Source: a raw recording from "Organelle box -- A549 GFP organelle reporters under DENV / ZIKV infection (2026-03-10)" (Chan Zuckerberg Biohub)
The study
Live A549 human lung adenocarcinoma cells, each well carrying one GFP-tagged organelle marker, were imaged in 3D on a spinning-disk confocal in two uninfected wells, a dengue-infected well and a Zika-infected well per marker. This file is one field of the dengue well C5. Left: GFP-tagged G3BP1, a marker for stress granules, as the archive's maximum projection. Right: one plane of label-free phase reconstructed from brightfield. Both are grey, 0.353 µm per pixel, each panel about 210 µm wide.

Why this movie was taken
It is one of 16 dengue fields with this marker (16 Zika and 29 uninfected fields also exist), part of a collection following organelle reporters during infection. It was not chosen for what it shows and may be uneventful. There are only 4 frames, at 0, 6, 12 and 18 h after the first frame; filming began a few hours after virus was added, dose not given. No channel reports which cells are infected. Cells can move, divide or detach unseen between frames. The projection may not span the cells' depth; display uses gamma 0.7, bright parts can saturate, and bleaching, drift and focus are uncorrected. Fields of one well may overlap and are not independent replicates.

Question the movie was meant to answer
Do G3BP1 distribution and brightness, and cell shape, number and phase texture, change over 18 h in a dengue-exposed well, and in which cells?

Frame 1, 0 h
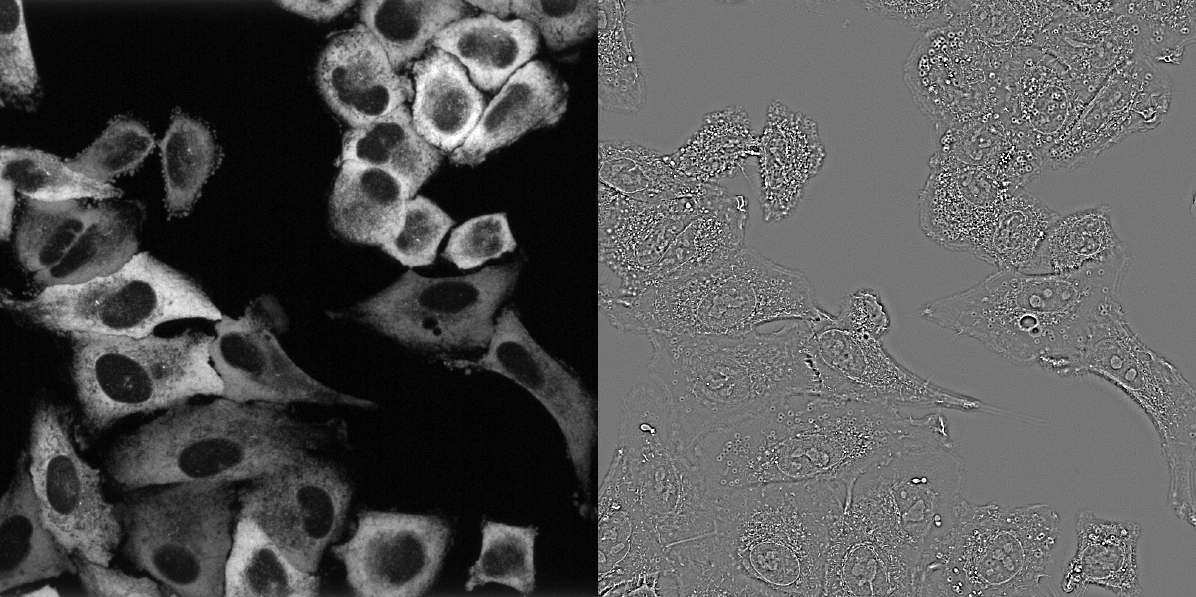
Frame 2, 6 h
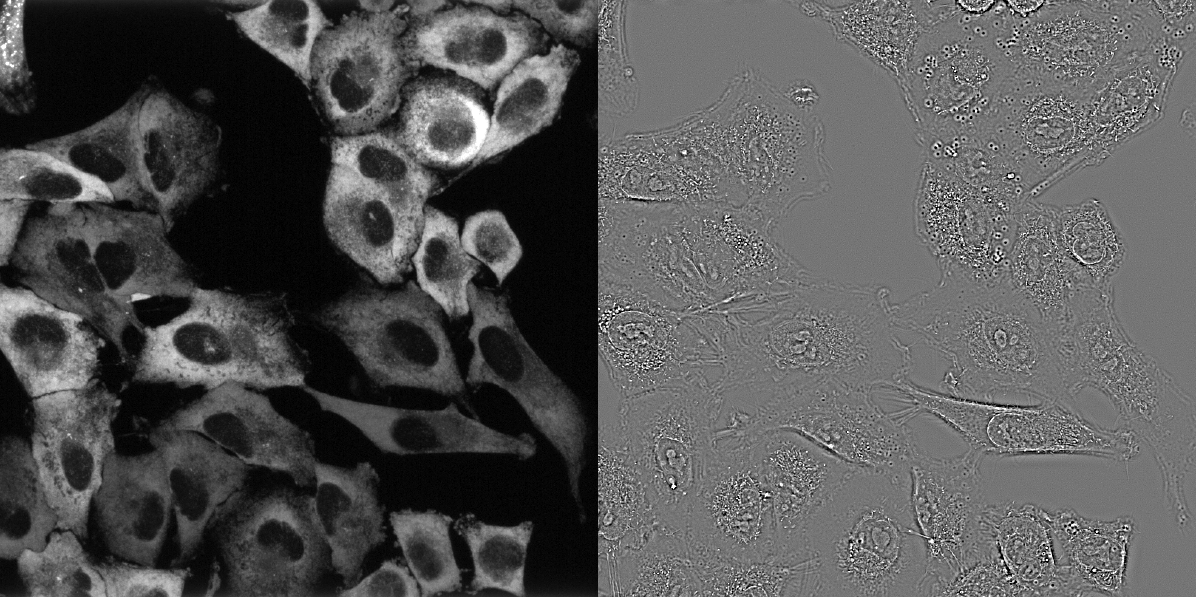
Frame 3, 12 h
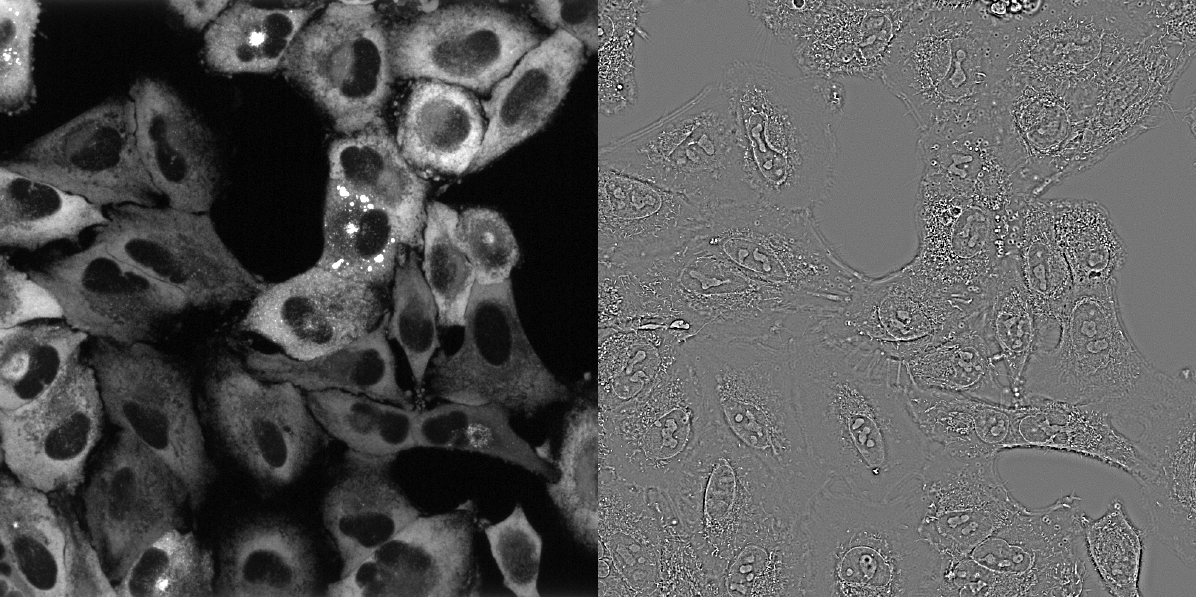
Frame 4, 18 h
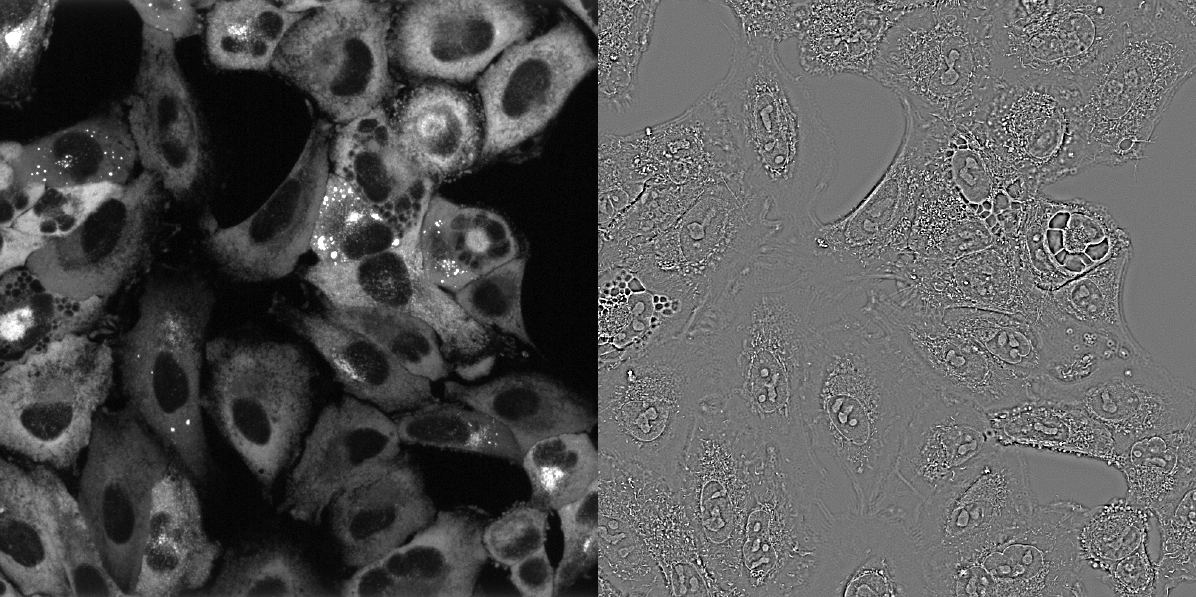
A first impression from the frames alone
G3BP1 masses may pass through a hollow-ring stage before becoming filled juxtanuclear bodies. At 12 h the left-border cell holds a ring of G3BP1 about 6 µm across with a dimmer core, beside its nucleus. At 18 h the probable same cell holds a brighter, filled, irregular mass. The former crescent cell shows a bright ring beside its nucleus only at 18 h. A ring is unlike ordinary scattered stress granules. It suggests G3BP1 coating a pre-existing body such as the centrosome/Golgi region, an aggresome or crowded viral replication membranes, and later filling or collapsing onto it. The ring-to-filled sequence is inferred from one probable cell track; a projection could also make a shell look like a ring.

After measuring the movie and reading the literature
G3BP1 ring by nucleus; filling not shown
In a dengue-exposed well, 2 of 8 bright bodies of a stress-granule protein examined beside the nucleus looked ring-like; only one could be followed, probably in the same cell, and six hours later it was larger and brighter but still pitted, so ring-then-fill is not established.

The decisive tests, z-stacks, frequent imaging and infection or organelle markers, are not available, so whether G3BP1 rings are shells that later fill cannot be told here.

G3BP1 is normally spread through the cytoplasm and condenses into scattered stress granules under stress. Eight conspicuous bodies beside nuclei were examined, five here and three in DENV15. Two were rings at some frame. One ring could be followed, probably in the same cell, and none became wholly filled.

What is seen: at 12 h the left-border cell has a closed, unsaturated ring, crest about 0.61, centre about 0.4, cytoplasm 0.47. Its crest is 3.5-5 µm across, the body about 9.5 µm and clipped by the border. At 18 h the former crescent cell has an uneven ring 4-6 µm across, but its surroundings look almost as bright.

Neighbour order and nuclear shape make it probable that the left cell is the same at 18 h. Its body is then larger and brighter. The core-to-middle ratio rises from 0.89 to 1.08, which favours filling; an off-centre pit at half the surrounding level speaks against complete filling. That pit may be a ring remnant or a gap between lobes. 

The other six bodies were solid or granular with no ring seen, though two were not checked a frame earlier. The small rounded cell goes from a tiny filled spot to a nearly flat disc, if it is one cell. In DENV15 a pair with scattered granules at 12 h has compact masses at 18 h. A short ring stage could fall between frames.

By unblinded eye at whole-field size, 0 of 2 uninfected movies have bright rings or large masses, but dim juxtanuclear zones occur there. Automatic ring counts were nonspecific and did not favour dengue. All dengue fields share one well, and infection of these cells is unknown.

A maximum projection could make a dome, thin layer or surrounded vesicle look like a ring; the ring's modest contrast allows this. 

The inferred best account is that G3BP1 collects in or on a crowded juxtanuclear compartment of variable appearance. Nearest published work: one-sided, vimentin-caged replication clusters in A549 with WNV or Zika. ER clusters converge beside the nucleus with Zika, stated similar for dengue; G3BP1 meets Zika dsRNA and dengue RNA in puncta. None of the passages read shows a G3BP1 ring becoming solid. The record has no results or paper.

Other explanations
(1) True shell that later fills: about 0.10. For: 1 probable track, core/mid 0.89 to 1.08. Against: pit persists; 0 of 8 completed it; no ring seen before solid bodies, although 6 h sampling could miss a short stage.
(2) Projection geometry: a thin layer or cytoplasm over or around a dome or vesicle: about 0.18. For: ring 1 crest is only about 1.3 times cytoplasm and its centre is close to cytoplasm level; ring 2 resembles its surroundings in brightness. Against: no empty vesicle-like disc in phase at the ring (one phase plane only); at 18 h the left body far exceeds one patch of remaining cytoplasm (about 0.75 against 0.26).
(3) Stress granules gathered at the centrosome: about 0.10. For: in DENV15 a neighbouring pair has scattered granules at 12 h and compact granular masses at 18 h, identity by position. Against: ring 1 is smooth.
(4) Different cells at 12 and 18 h: about 0.15, overlapping with the above. Against: neighbour order.
(5) Saturation, bleaching or spliced frames: about 0.02. Ring pixels are unsaturated; bleaching would not make a ring.

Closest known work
Nearest: PMC13288479 (opened): WNV and ZIKV in A549; replication vesicles cluster on one side of the nucleus at the MTOC inside a vimentin cage; G3BP1 stain shows stress granules in about 30% of WNV-infected cells. Same: cell line, one-sided juxtanuclear cluster. Differs: fixed cells, dengue not found in passages read, no G3BP1 ring in passages read. 
PMC10754076 (opened): live ER imaging in ZIKV-infected HeLa; clusters merge into perinuclear compartments, DENV stated similar. Differs: no G3BP1 in passages read. 
PMC6613768 (opened): G3BP1 colocalises with dsRNA in ZIKV-infected cells. Differs: Zika, fixed, no ring sequence in passages read. 
PMC4081823 (opened): G3BP1 with DENV-2 RNA in cytoplasmic puncta, HuH-7. Differs: puncta. 
PMC12968617 (opened): DENV-2 compacts vimentin near the nucleus in U2OS. Differs: no G3BP1. 
PMC13387004 (opened): HCV G3BP1 rings round lipid droplets. Differs: other virus and organelle. 
PMC5225315 (not opened; abstract opening): DENV/ZIKV translation repression. 
Left as new: only that live G3BP1-GFP can show a ring-like juxtanuclear body in a dengue-exposed well (2 cells); the literature read was passages, not whole papers.

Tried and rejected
Needed tests that could not be run: z-stack for shell or dome; short-interval tracking; infection, ER, centrosome or viral markers. 
Whole-field registration: fluorescence and phase disagreed by tens of pixels; identity judged from neighbours. 
Ring template: recovered both rings (0.30, 0.24), but the number of hits was no higher in dengue (at the 0.25 level, highest count 57 in an uninfected frame); nonspecific, so it gives no support to infection dependence. Brightness limits left 544 hits, spread over infected and uninfected frames, mostly texture in a sample of 70. 
Isolated-blob filter: known masses 0.79, 0.60, 1.42, 1.21, but the crescent ring only 0.30, and many hits on cell corners including uninfected ones; only its gallery was used. 
Otsu shape measure took a C-shaped part of the crescent ring, so its core/mid 1.15 does not describe that ring. 
DENV7 and both uninfected movies were seen only at whole-field size, unblinded.

